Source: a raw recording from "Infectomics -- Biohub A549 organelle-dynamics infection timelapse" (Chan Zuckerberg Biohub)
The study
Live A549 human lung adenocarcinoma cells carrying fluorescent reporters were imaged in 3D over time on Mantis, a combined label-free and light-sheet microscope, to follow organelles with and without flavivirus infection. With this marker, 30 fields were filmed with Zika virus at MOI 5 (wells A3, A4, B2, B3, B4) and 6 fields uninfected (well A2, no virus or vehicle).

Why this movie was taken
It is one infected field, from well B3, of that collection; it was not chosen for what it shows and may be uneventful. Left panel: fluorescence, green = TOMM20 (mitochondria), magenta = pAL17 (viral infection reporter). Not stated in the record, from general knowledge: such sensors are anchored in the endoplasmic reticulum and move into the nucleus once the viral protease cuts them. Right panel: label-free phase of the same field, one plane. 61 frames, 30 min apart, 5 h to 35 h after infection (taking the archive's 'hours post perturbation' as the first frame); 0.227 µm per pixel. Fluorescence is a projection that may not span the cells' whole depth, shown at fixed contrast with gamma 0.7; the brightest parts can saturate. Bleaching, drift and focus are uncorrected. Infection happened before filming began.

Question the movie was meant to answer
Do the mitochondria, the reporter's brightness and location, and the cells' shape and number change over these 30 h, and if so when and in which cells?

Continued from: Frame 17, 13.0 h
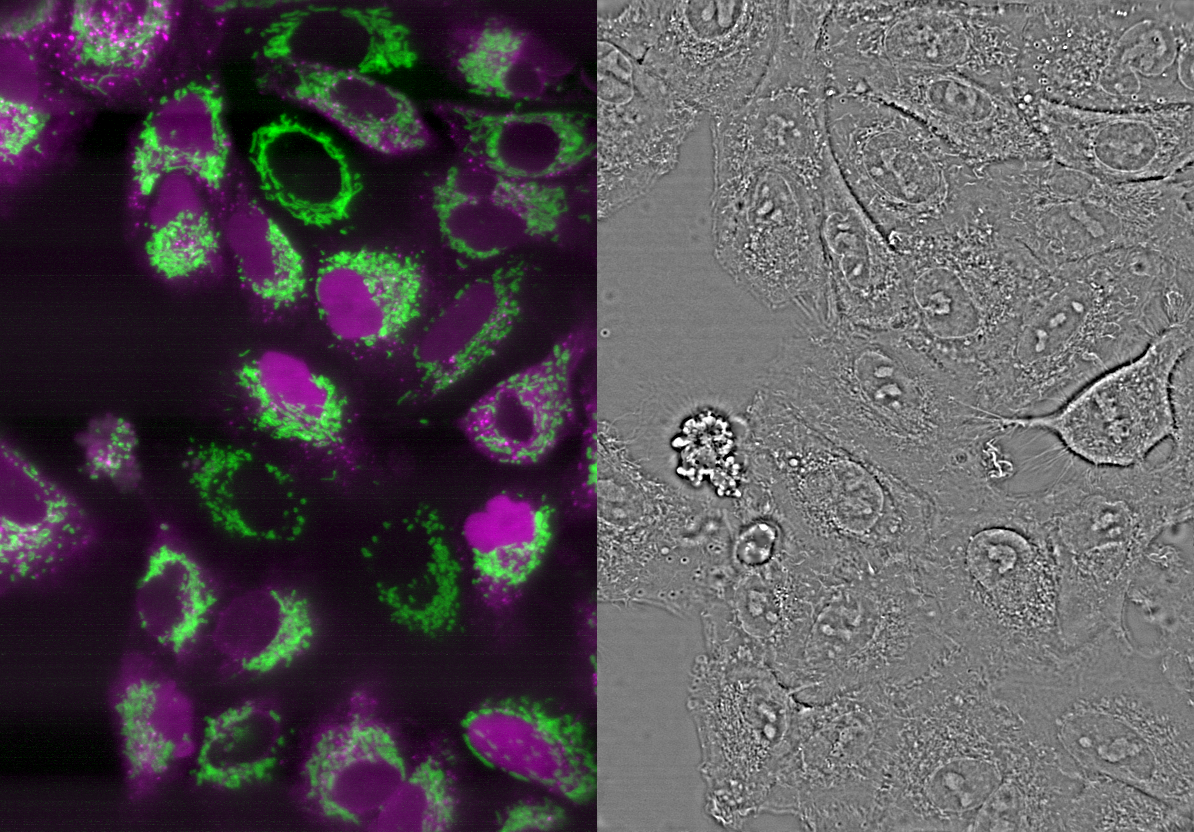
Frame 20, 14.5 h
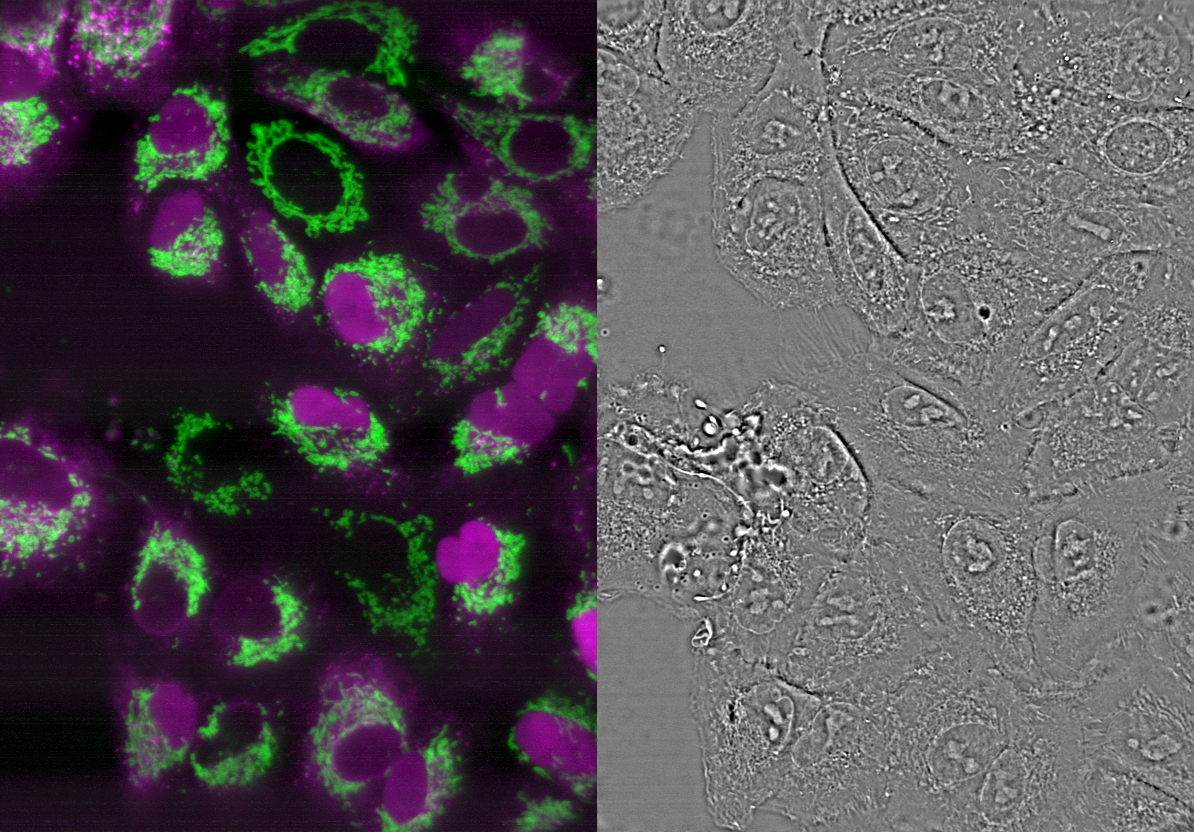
The large right-hand cell has completed mitosis, so its contraction was mitotic rather than stress. By 13.5 h it had become two separate bodies sharing the TOMM20, and by 14.0 h both held diffuse nuclear pAL17. They are now flat, with large nuclei side by side and mitochondria gathered on opposite outer sides. As with the earlier pair, synchronous return of the signal favours re-import over fresh cleavage.

The strongly pAL17-positive nucleus just below keeps a deep cleft facing away from most of its mitochondria. The nucleus left of centre has gone from oval to flattened and notched, with mitochondria filling the space beside it. A growing perinuclear compartment, such as Zika's ER-derived factory, could press on it, but this is a guess.

The apoptotic cell has disintegrated: its bleb cluster has broken into scattered vesicles and its TOMM20 has nearly vanished. Neighbours have spread around the remains and may be engulfing them, though simple lysis would look similar. The two low-reporter cells still have fragmented mitochondria.

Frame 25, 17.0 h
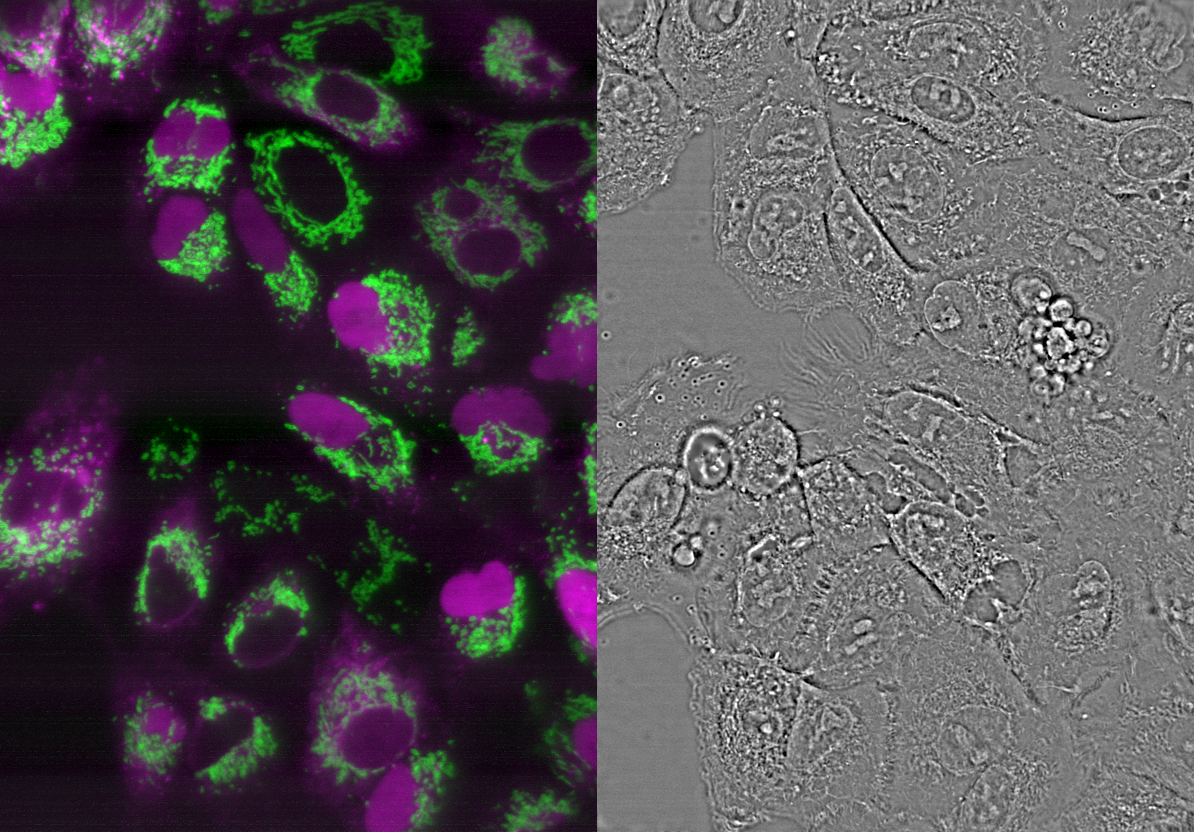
A second cell has died, probably by apoptosis. The modestly pAL17-positive cell right of centre still had a nucleus with nucleoli at 16.0 h, contracted by 16.5 h, and is now a cluster of blebs with shrunken TOMM20 and no distinct nuclear reporter. Viral causation remains unproven, as death came without a clear nuclear pAL17 surge.

The left-hand low-reporter cell rounded by 16.0 h and divided by 16.5 h, sharing out its already fragmented mitochondria, so fission did not prevent mitosis. Its right-hand neighbour is contracting again, for mitosis or under stress.

Two pAL17-positive cells, the one left of centre and a daughter of the 13.5 h division, now have mitochondria encircling a juxtanuclear zone; the daughter's holds reporter puncta. This strengthens the guess of an ER-derived viral factory. A centrosome-Golgi region could look similar, and the two need not exclude each other: in other cells Zika's ring-shaped compartment forms around the centrosome and Golgi (PMC8699624).

The narrow upper cell, the lower daughter of the 8.0 h division, has moved its mitochondria to one end, which leaves its pAL17-filled nucleus uncovered and easier to see. The nuclear signal itself is no higher than at 14.5 h, so this cell gives no evidence of fresh cleavage.

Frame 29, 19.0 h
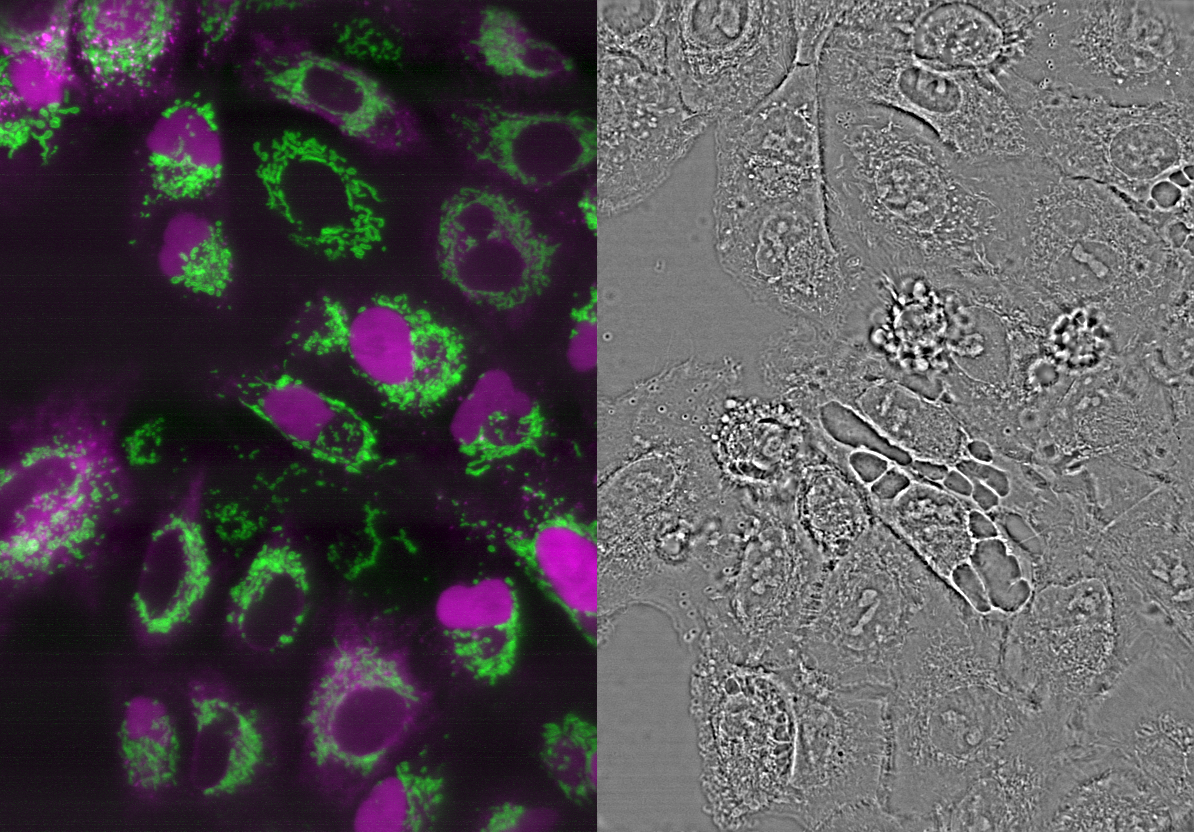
The narrow upper cell, the lower daughter of the 8.0 h division, has died, probably by apoptosis, and death was abrupt. At 18.5 h it was still elongated, with a pAL17-positive nucleus; by 19.0 h it was a cluster of blebs with clumped TOMM20 and no nuclear reporter. As with the earlier deaths, no nuclear pAL17 rise came first, so viral causation stays plausible but unproven. By the gap, a nearly reporter-free daughter of the 16.5 h division had a coarse, blebbed rim around a smooth sphere by 18.0 h. Its fragmented mitochondria persist, so it is probably stressed, or is engulfing the rounded remains that lay against it at 17.5 h, rather than dead.

The cell below the newly dead one now has mitochondria encircling a juxtanuclear zone, and its nucleus is flattened against it. Its nuclear pAL17 has held up, whereas nuclei in uninfected wells have dimmed. With this third case, and the right-hand daughter's nucleus more deformed beside its own zone, a growing viral factory looks likelier, still unproven.

Clear compartments have enlarged between two central cells. They are probably gaps bridged by strands as the cells retract; virus-induced vacuoles are an alternative. The cell at the top edge has contracted onto retraction fibres, for mitosis or under stress.

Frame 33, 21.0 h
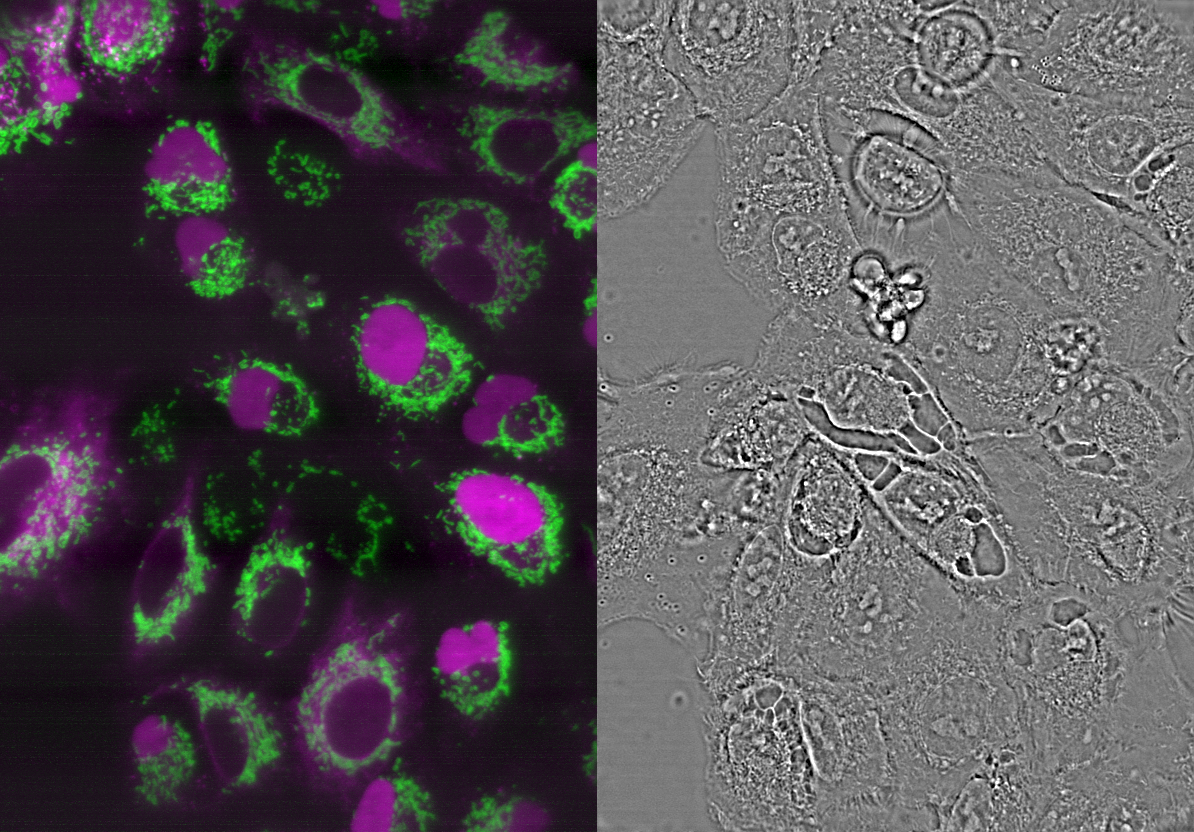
The probable viral compartment is consolidating in the pAL17-positive cells, and this organisation is spreading. In the deformed right-hand daughter, mitochondria have closed into a near-complete ring around the juxtanuclear zone, and its two nuclear lobes now wrap around that zone. The cell with the brightest nucleus, which has moved in from the right edge, and the lower of the upper-left pair also have ringed zones. Below, the strongly positive nucleus has become multilobed. Recurrence mainly in cells with nuclear reporter favours an ER-derived factory excluding mitochondria and pressing on the nucleus, though a centrosome-Golgi region remains possible.

Two low-reporter cells near the top are rounded without dividing: one contracted by 19.5 h, the other has stayed drawn in since 18.0 h. Delayed mitosis or stress could explain both.

The narrow cell's remains are disintegrating, their TOMM20 fading. By contrast, the cell by the gap has lost its blebbed rim and flattened again with mitochondria present. Its sister from the 16.5 h division has gone the other way, shrinking into a compact body surrounded by a clear halo. Clear compartments have shrunk between the central cells but also appear beside pAL17-positive cells at lower left and lower right; gaps or vacuoles remain possible.

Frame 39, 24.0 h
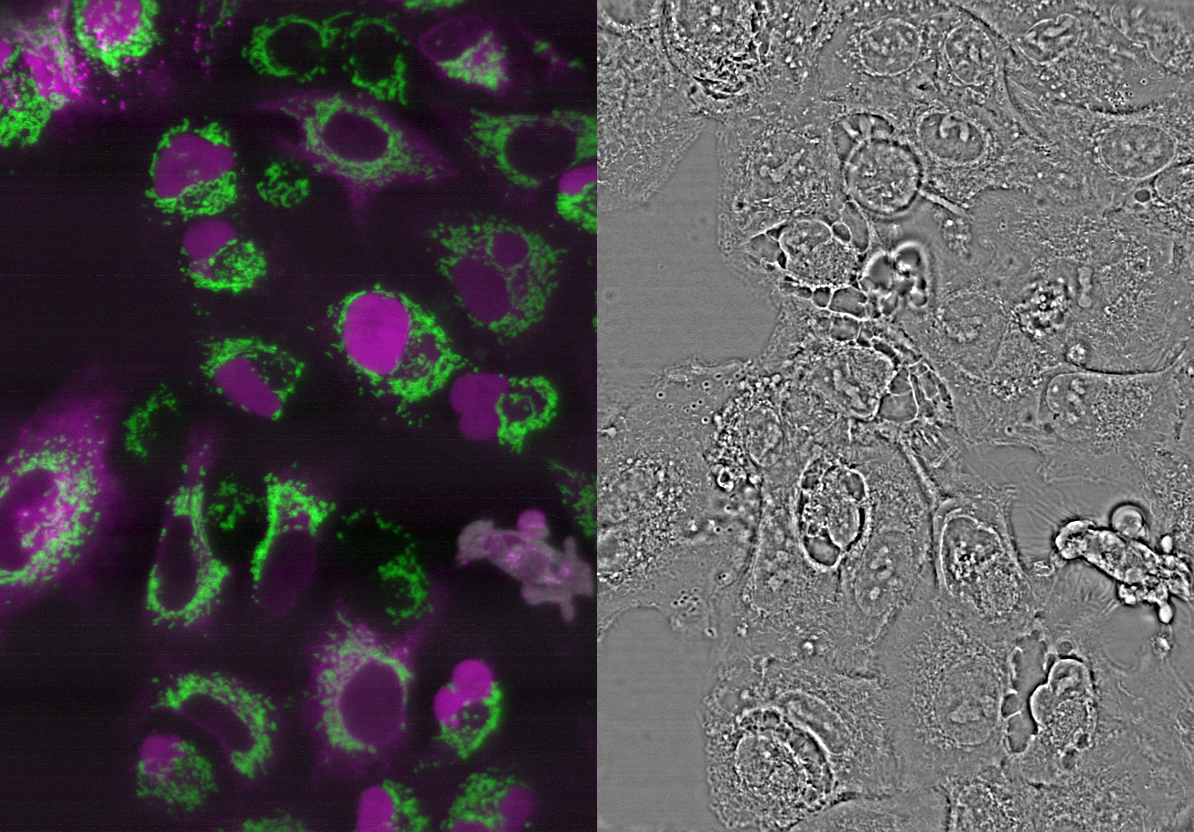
The cell with the brightest pAL17 nucleus has died, making this the strongest link so far between reporter, putative viral compartment and death. At 22.5 h its nucleus was intact beside a mitochondria-ringed zone; by 23.0 h it had collapsed into blebs, probably apoptosis. By 24.0 h its remains are jagged, with TOMM20 and dimmed pAL17 mixed diffusely through them, suggesting that organelle boundaries have failed and soluble reporter has leaked, although dead-cell autofluorescence may contribute. Other cells with ringed zones survive, so the compartment does not dictate when a cell dies.

Left of centre, the nucleus has flattened into an oblique bar against its zone, consistent with continued pressure.

Cells without strong nuclear reporter still divide. At the upper right, a cell rounded by 21.5 h with its chromosomes lined up as a metaphase plate, and was two by 22.0 h. The low-reporter cell at the top edge also divided by 22.0 h, about four hours after it first contracted, and its daughters now have separate nuclei ringed by TOMM20. Its neighbour has stayed domed for about five hours with compact mitochondria, favouring stress, arrest or a slow mitosis.

Clear compartments now border the lower upper-left cell; retraction gaps remain likely, but vacuoles are not excluded.

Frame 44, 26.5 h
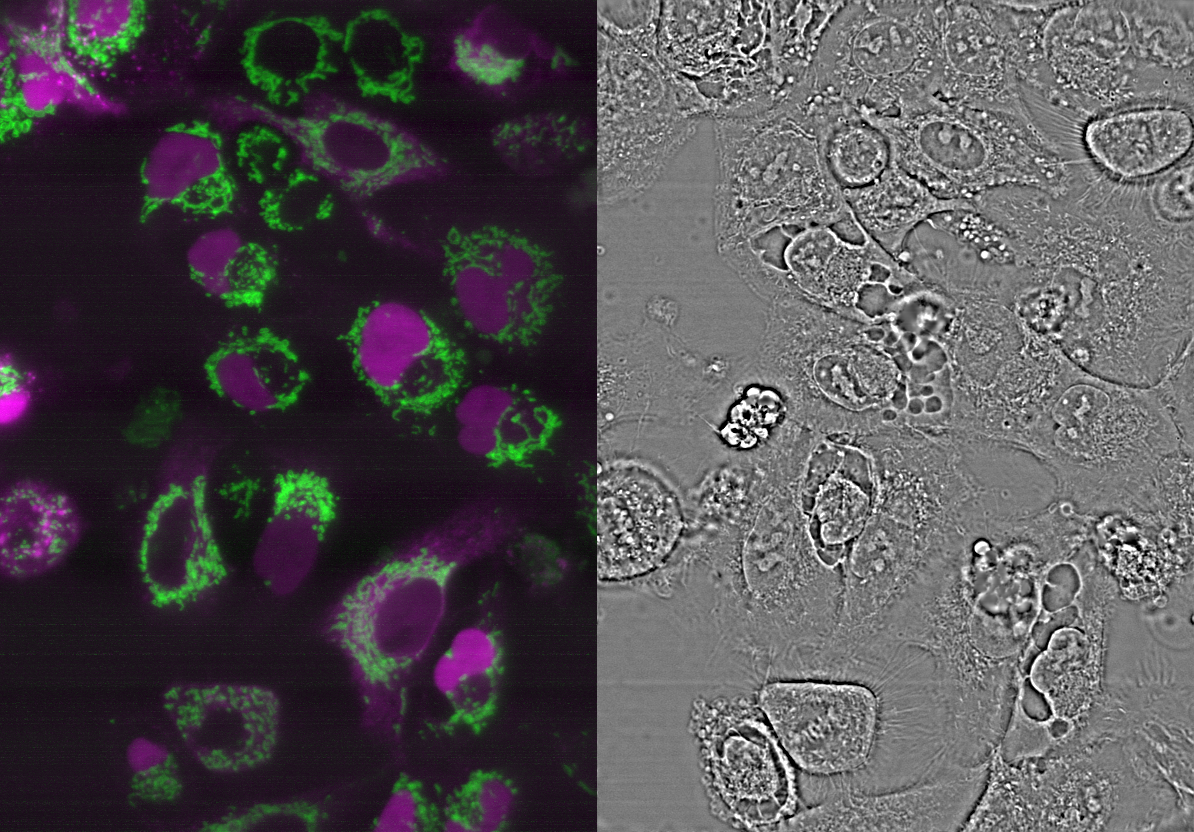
Three cells have died, two with little reporter and one with a bright nucleus, while other cells still round or divide, so death is not tracking nuclear pAL17 alone. At the right edge, a strongly reporter-positive cell with mitochondria ringed around a hollow zone blebbed by 24.5 h, its TOMM20 turning diffuse; it is the second such cell to die. The cell by the gap, a daughter of the 16.5 h division, broke into tight blebs by 24.5 h as its TOMM20 became a faint smear, suggesting lost mitochondrial integrity. A central-lower cell, the right-hand of the two whose mitochondria fragmented early, kept TOMM20 at 25.5 h, then blebbed and lost it by 26.0 h. Weak reporter may hide infection in both.

The long-domed upper cell probably divided around 26.0 h: two TOMM20 rings now accompany a rounded and a flatter body, so delayed mitosis fits better than stress or arrest.

The large left-edge cell rounded by 26.0 h, dispersing mitochondria and reporter puncta, probably entering mitosis. Two more cells, lower left and upper right, have contracted onto retraction fibres by 26.5 h, for mitosis or under stress.

Ringed zones and strong nuclear pAL17 persist in the surviving reporter-positive cells, without a further surge.

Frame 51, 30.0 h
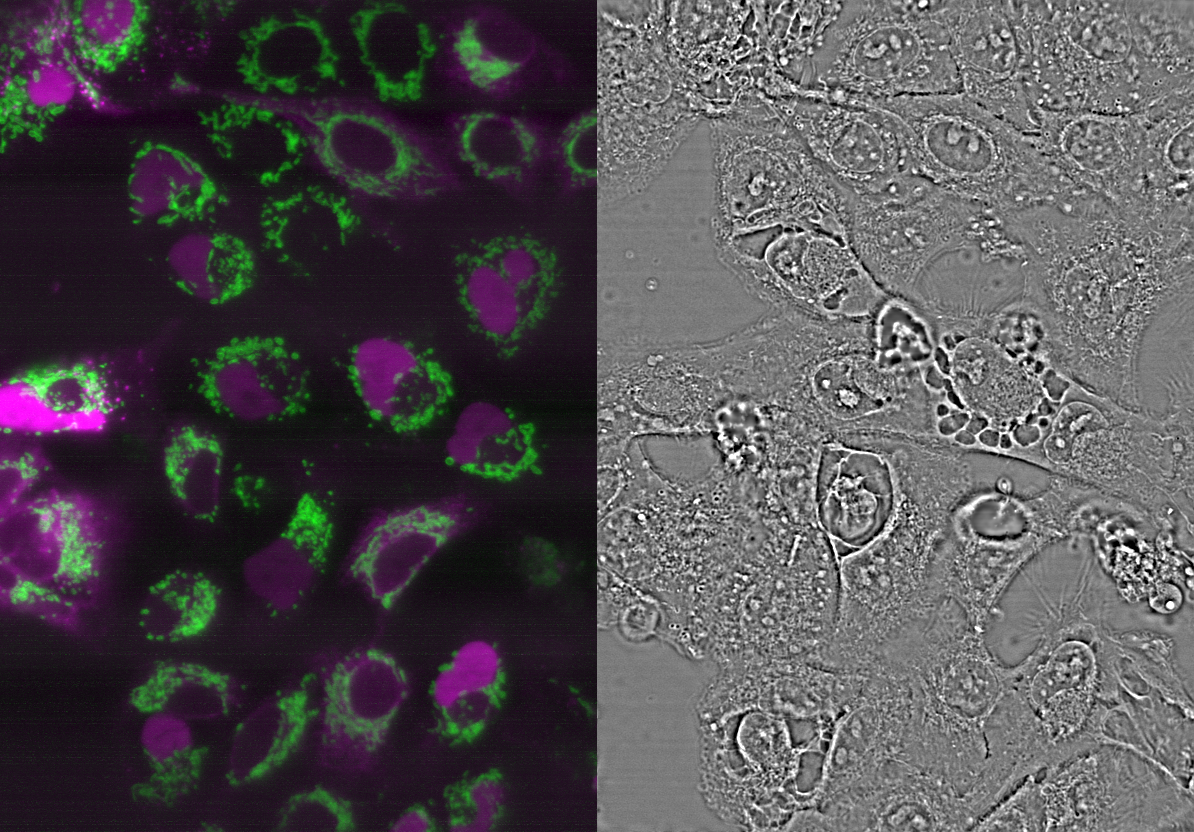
Mitosis now dominates, and it falls in cells without strong nuclear pAL17. The three contracted cells at the left edge, lower left and upper right had each become two by 27.0 h, then flattened, so their rounding was mitotic. A low-reporter cell left of centre became two by 29.0 h. The large central-lower cell rounded by 29.0 h, scattering its mitochondria and reporter puncta; by 29.5 h its two daughters were linked by a thin strand. The left-edge daughters' pAL17 is largely cytoplasmic, as expected of uncut ER-anchored reporter.

A very different cell has migrated in above them from outside the field since 26.5 h. Its nucleus was already near or at saturation with pAL17 on arrival, and by 27.5 h its mitochondria could be seen to ring a juxtanuclear zone, so its reporter accumulated unseen.

No cell with strong nuclear reporter and a ringed zone visibly divided. This suggests that advanced infection delays or arrests the cycle, although few cells were followed.

Clear compartments now ring the central cell with a bright nucleus, having appeared by 29.0 h, while those beside the lower-right cell have gone. Such reversibility suits retraction gaps, but their recurrence beside reporter-positive cells keeps virus-induced vacuoles possible. No new death is evident.

